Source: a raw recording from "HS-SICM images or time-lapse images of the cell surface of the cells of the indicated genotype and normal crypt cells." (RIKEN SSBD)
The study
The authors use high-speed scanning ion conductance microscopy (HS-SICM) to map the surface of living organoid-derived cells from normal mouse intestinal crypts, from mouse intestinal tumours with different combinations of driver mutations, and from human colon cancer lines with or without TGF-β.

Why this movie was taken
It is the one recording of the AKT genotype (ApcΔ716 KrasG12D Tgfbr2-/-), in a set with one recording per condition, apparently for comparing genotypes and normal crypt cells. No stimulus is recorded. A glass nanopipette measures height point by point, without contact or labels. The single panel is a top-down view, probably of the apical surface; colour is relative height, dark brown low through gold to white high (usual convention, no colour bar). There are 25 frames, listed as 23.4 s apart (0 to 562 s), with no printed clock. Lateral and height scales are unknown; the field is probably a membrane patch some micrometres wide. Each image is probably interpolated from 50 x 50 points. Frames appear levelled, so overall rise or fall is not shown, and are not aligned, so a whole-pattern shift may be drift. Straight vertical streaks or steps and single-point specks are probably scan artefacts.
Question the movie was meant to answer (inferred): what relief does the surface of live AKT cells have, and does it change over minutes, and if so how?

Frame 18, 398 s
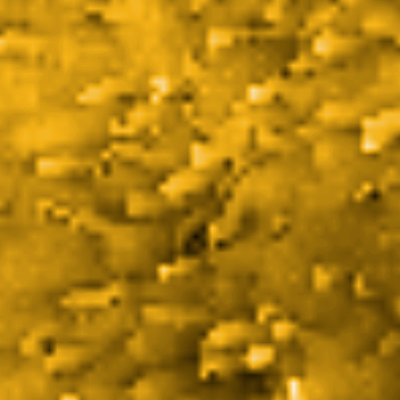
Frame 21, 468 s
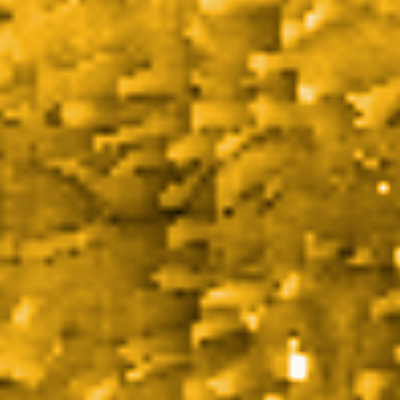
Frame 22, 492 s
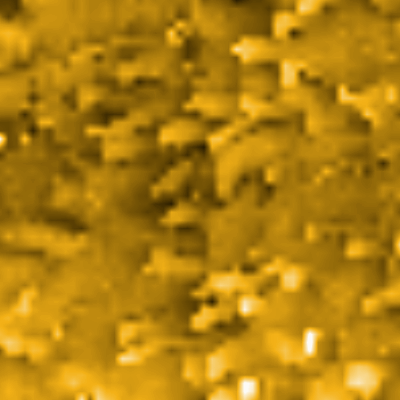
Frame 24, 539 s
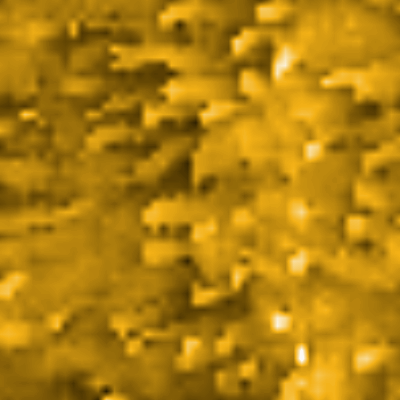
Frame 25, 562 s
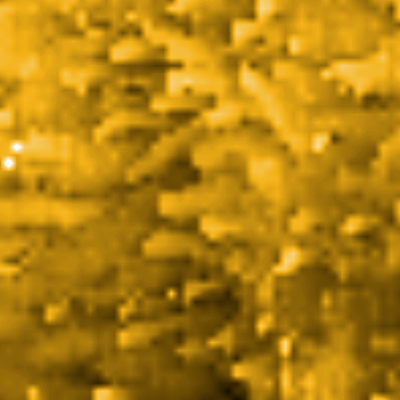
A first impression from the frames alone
Thin lines converge on one point around smooth membrane, like a three-way cell border. Frames: at 445 s a straight thin ridge and a second low line slope toward each other. At 468 s they approach a narrow dark line that continues toward the hollow. At 515 s smooth wedges again taper to about the drift-expected point. The notes treat the marginal ridge as a fold and do not describe this Y. Established knowledge: epithelial apical surfaces have bicellular borders that meet at tricellular vertices. Inference: these lines could be cell-cell borders, so several cells may share the field and some 'ridge turnover' may be junction relief. The dark arm runs nearly along a scan row, so it could be a line artefact.

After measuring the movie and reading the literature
Lines point together briefly, no cell corner shown
In 3 of 25 frames of one movie, two thin ridges on a tumour cell surface point towards a dark trough, but the ridges are a different kind of relief from the trough and one soon tilts away, so this gives no good evidence that three cells meet there.

What cannot be tested comes first: there are no junction labels, no unlevelled heights and no scale, so a cell border can be neither proved nor ruled out. All counts concern one site in one AKT recording.

The first reader saw two thin lines and a dark line converge beside smooth membrane and suggested that three cells meet there. The parts exist. After following a drift of about one scan row per frame, the upper ridge exceeds random texture in frames 11, 15 and 19 and is weaker in 20-21; the lower line is visible in 19-24 but rarely exceeds the strict null. Their extensions cross within about 6 x 3 scan points in 3 of the 6 frames from 19 to 24. The third arm is real relief: its darkest row moves at -1.11 rows per frame against a drift of -1.13, matched by 1 of 105 random bands, and it stays dark under three background treatments. This answers the reader's worry that it was a scan-line fault.

The three-cell reading is still not supported. Two arms are raised ridges and one is a trough, and the lower line stops short of the crossing. Between frames 21 and 22 that line changes tilt by about 40 degrees and the crossing leaves the field. The trough site was bright in frame 16 and among the darkest patches from frame 19, with weaker dark episodes in 9 and 12. The reader's own test, averaging aligned frames, leaves the site ordinary: 41-64% of windows score as high on a three-arm detector, whereas an implanted Y reached the top 7%. Aligned averaging does keep more contrast than unaligned, but so does the whole image.

Evidence against my reading: the crossings agree for three frames, the trough lasts seven, and 10 of 18 strong segments sampled elsewhere persisted to the next frame with little rotation, so lines here are not all fleeting.

None of four other movies shows a match in eight sampled frames each; AKTP has deeper curved grooves that look different.

The best account, by inference, is mobile membrane folds beside a trough, briefly pointing the same way. Levelling, row streaking, interpolation and choosing three frames could all make a Y look cleaner than it is. The nearest paper opened, on osteoblasts, shows thin moving ruffles streaked along the scan axis; ridged relief was found in every cell type in another survey (cited). Nothing established is left as new. The source paper was not found and the record does not mention borders.

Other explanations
1. Three-way cell border: about 7%. For: three consistent crossings and a drift-following third arm. Against: mixed sign, no meeting, lower-line tilt change, site ordinary to the three-arm detector, trough not dark in f16-18. 
2. A two-cell border formed by the upper ridge's dark flank and the trough, with the lower ridge an unrelated fold: about 13%. For: long-lived ridge, trough lasting f19-25. Against: ridge angle change, bright phase at f16, no label. Not excluded. 
3. Scan or processing artefact: about 10% for the visual Y as a whole. Streaking along rows (neighbour correlation 0.70-0.77 along rows, 0.58-0.66 across), levelling, interpolation of 50 x 50 points and picking a few frames could sharpen or suggest the figure, including the thin one-row line in f21. A fixed scan-row fault as cause of the trough was tested and came out negative.

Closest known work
Nearest: PMC7961864 (opened, passages): SICM of living osteoblasts shows thin flexible dorsal ruffles 100-300 nm high that move during acquisition and look streaked along the fast scan axis. Same: thin mobile ridges, non-contact SICM, streaks. Differs: cell type, 68 min per image, no converging lines. What is left as new: nothing established; only an unlabelled, brief alignment of ridges in one AKT recording. 
PMC7443568 (opened, passage): cites Adler et al. 2010, that every cell type they examined live had ridges, undulations and projections. Ridges are ordinary; no Y. 
PMC13087940 (opened, passages): review including high-speed SICM of microvilli on A431 cells (Ida 2017). Same method; no vertices in the passages read. 
PMC5054848 (opened, passages): microvilli of living cells by AFM; nothing on borders in those passages. 
PMC5241865 (not opened, abstract opening seen): tricellular contacts in intestinal epithelium; the biology of the first reader's idea, not surface relief.

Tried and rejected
Path tracing by dynamic programming scored no better than random windows (null fractions 0.49-0.85 for the upper ridge in f19-21, 0.19-0.53 for the lower), since rough texture scores highly; the crossings in a check rest on these traces, and the straight-segment test only partly backs them. The chance rate of three similar crossings was not measured. The three-arm detector is only moderately sensitive (implanted Y in the top 7%), so a faint Y is not excluded. Fixed-row artefact for the trough rejected. An earlier draft said that there was no trough before f19; a check shows moderate darkness in f9 and f12, so that is narrowed. It also said averaging shows nothing; aligned averaging does keep more contrast than unaligned, but everywhere in the image.

